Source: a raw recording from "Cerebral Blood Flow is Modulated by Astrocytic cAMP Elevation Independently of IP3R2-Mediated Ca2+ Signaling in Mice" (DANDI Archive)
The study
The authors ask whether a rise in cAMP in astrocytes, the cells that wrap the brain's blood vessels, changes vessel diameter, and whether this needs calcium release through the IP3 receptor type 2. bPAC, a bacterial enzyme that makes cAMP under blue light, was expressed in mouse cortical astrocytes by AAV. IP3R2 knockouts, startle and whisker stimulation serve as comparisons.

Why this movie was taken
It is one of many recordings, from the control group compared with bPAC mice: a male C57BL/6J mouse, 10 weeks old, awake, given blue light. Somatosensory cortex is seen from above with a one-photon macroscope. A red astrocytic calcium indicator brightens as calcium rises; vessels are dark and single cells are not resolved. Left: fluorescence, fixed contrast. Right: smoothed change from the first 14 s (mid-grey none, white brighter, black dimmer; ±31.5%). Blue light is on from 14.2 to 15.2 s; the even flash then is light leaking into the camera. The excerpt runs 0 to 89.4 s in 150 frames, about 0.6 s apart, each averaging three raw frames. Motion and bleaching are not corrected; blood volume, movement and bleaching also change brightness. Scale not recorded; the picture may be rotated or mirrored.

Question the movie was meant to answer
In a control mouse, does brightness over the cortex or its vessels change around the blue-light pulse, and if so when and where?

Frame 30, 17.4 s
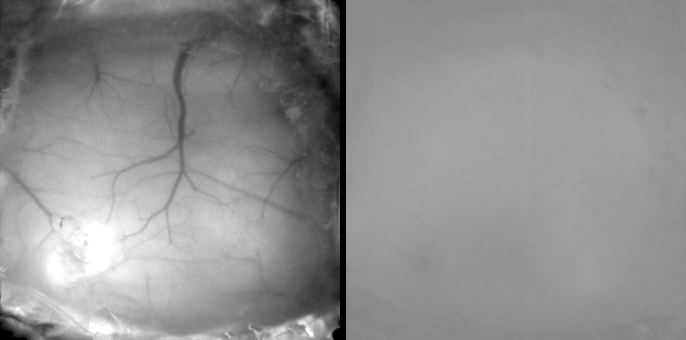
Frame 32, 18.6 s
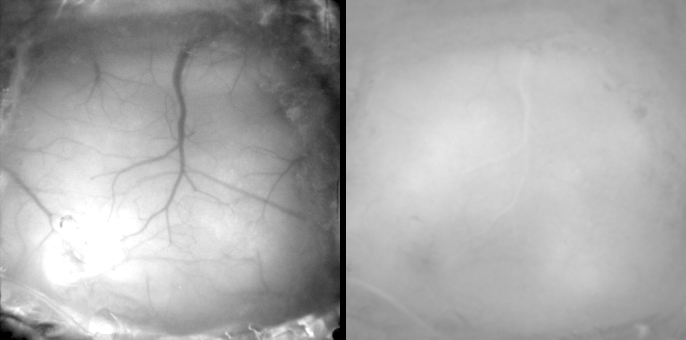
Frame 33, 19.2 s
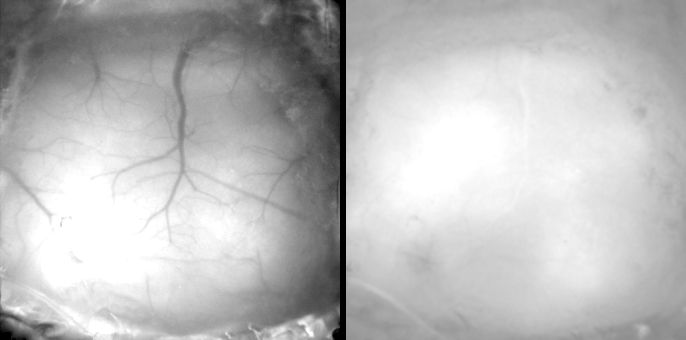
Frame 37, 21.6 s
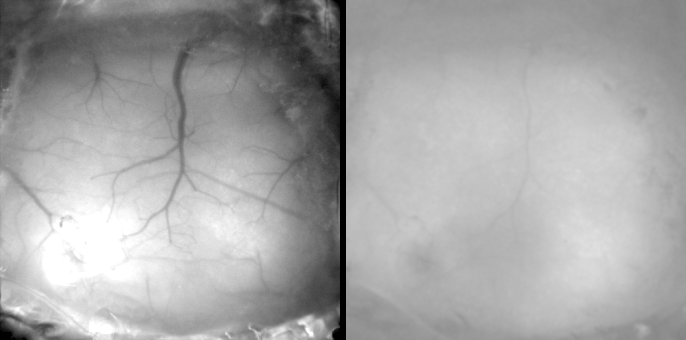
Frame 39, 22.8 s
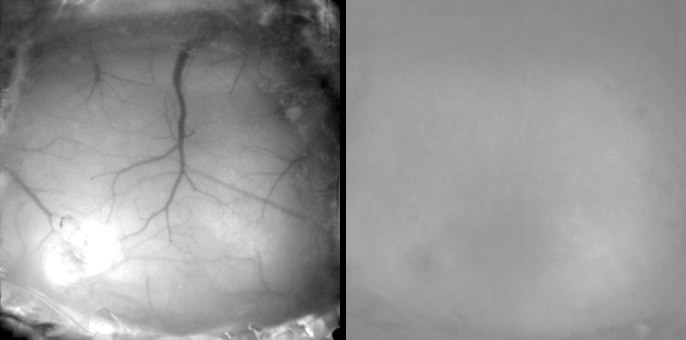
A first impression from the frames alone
Vessels change from light to dark in the tributaries before the upper trunk. At 18.6 s the trunk and branches are lighter than the tissue. At 20.4 s the lower trunk and a lower branch already look dark while the upper trunk is still faintly light, and by 21.6 s the whole tree is dark. One vessel tree carrying opposite signs in a single frame is hard to get from a uniform focus, lamp or tissue change. Blood with more haemoglobin, or less oxygenated blood, moving from tributaries toward the root would do it, and would support the unproven guess that the trunk is a draining vein. Brighter tissue around the lower branches could bias the sign, so this is suggestive only.

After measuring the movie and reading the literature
Vein lightens then darkens; branch order is doubtful
When the cortex of an awake mouse brightens, a branching surface vessel turns slightly lighter and then slightly darker than the tissue beside it, usually earlier in its branches than near its root, but the order depends on which side is the reference and needs no blood moving down the vessel to explain it.

The tests that would show blood moving (flow direction, oxygenation, frames faster than 5 Hz) could not be run, and the test that could be run came out against it.

Seen: about four seconds after the blue pulse the cortex of this awake control mouse brightens by up to about 30%. The trunk of a surface vessel tree first becomes about 1% lighter than the tissue beside it and then 0.5-1.9% darker, above noise. The same light-then-dark change occurs in 3 of 3 further awake control movies, so in three mice. In the anaesthetised movie there is no rise and nothing to compare.

The order is weaker. Against both flanks, the branch crosses zero and reaches its minimum about one frame (0.6 s) before the upper trunk, and zero crossing runs branch-first in 7 of 7 rises of this mouse. But at the rise in question the half-descent time hardly differs, and against the right flank alone the zero-crossing order is absent or reversed in 4 of 7 rises, this one included. It is partial in the second mouse and inconsistent in the third. The clear order therefore belongs to one mouse of three.

I compared a delay along the vessel with a model that has no delay and adds, at each position, a share of tissue brightness. The second fits better in 7 of 7 rises of this mouse and in 14 of 15 cases over three mice, also when tissue is taken away from the flanks, and it regenerates the order. Synthetic delayed traces were recognised in 12-20 of 20 runs, the lowest hardly better than chance. Three results go the other way. At the first rise the margin is small and weights from other rises fail. The model gives only part of the delay of its minimum. A residual lag stays in 4 of 4 main-movie rises. A delay of a few tenths of a second is not excluded.

Averaging over 0.6 s cannot create an order in space, but it makes these lags sub-frame estimates; smoothing and the baseline choice can shift zero crossings.

Untested is the cause. With 560 nm excitation, less and then more haemoglobin absorption is a natural reading, and Eyre et al. report such a fall and rise in large draining veins at locomotion onset (PMC11931294). This fits a draining vein; the order adds nothing to that identification. No behaviour was recorded here, so arousal or movement is inference. The source paper could not be found. What remains new is a position-dependent reversal time in one mouse, without evidence of transport.

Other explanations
1. Haemoglobin-rich or less oxygenated blood carried from tributaries to root (about 15%). Shown for: after tissue is regressed out a residual lag of about 0.3-0.9 frame remains in 4 of 4 main-movie rises (rho -0.76 to -0.84). Against: it shrinks in 62 (rho -0.60, -0.79, -0.25; at most about 0.4 frame), pure delay loses in 14 of 15, right-flank order absent in 4 of 7, other mice partial or inconsistent. Untested: flow direction, oxygenation.

2. A real vascular gradient without transport, larger or longer near the sinus (about 20%). For: light phase largest in the trunk; Eyre et al. find the early HbT fall in large draining veins only. Untested: diameter and oxygenation; it cannot be separated from the mixture by one wavelength, because a tissue-timed vascular change would enter the same term.

3. Bright tissue gradient on one side biasing the reference (a contributor, not scored apart). Shown: L-R flank difference 2.7-2.9% at the distal branch at frame 35, order changes with flank.

4. Motion, focus, clipping. Motion 0.10 px at most; unclipped rises show the order. Focus change untested.

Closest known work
PMC11931294 (Eyre et al. 2025; opened), the nearest: in awake mice total haemoglobin in large draining veins near the sagittal sinus falls fast at locomotion onset and then rises; whisker-region artery and vein only rise. Same: less, then more absorption in a large surface trunk. Different: four wavelengths, region averages, locomotion recorded; no timing along one tree in the passages read. Left as new: only the position-dependent time of reversal along one tree, which is clear in one mouse and is not shown to be transport.

PMC5648115 (opened at passages): haemoglobin absorption pulls down raw wide-field fluorescence and is corrected with reflectance. Same confound, neuronal GCaMP6, no vessel timing.

PMC10487464 (opened at passages): awake thinned-skull macroscope with 560/40 excitation; arterioles of control mice also dilated to blue light, put down to visual startle. No vessel sign or order.

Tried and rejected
Left-panel contrast: saturated by the lower branch. Scaling plus offset of one shared time course: gives 0.86 of the 1.11-frame zero-crossing difference at the first rise but not the minimum. Pure delay: loses in 7 of 7 rises of this mouse, 14 of 15 over three mice. Fixed weights carried over between rises: fail at the first rise and at 62 frame 99. Part of a check was cut off; 95 and 06 were redone, 55 judged by eye only.

Could processing make it? Each frame averages three raw frames (0.6 s) for all pixels alike, which cannot create a spatial order but leaves differences under one frame to interpolation. Smoothing mixes thin vessels with tissue and can favour the tissue-timed part in branches (inference). Zero depends on the first 14 s as baseline; in 62 that baseline holds a large rise, so its zero crossings are shifted.

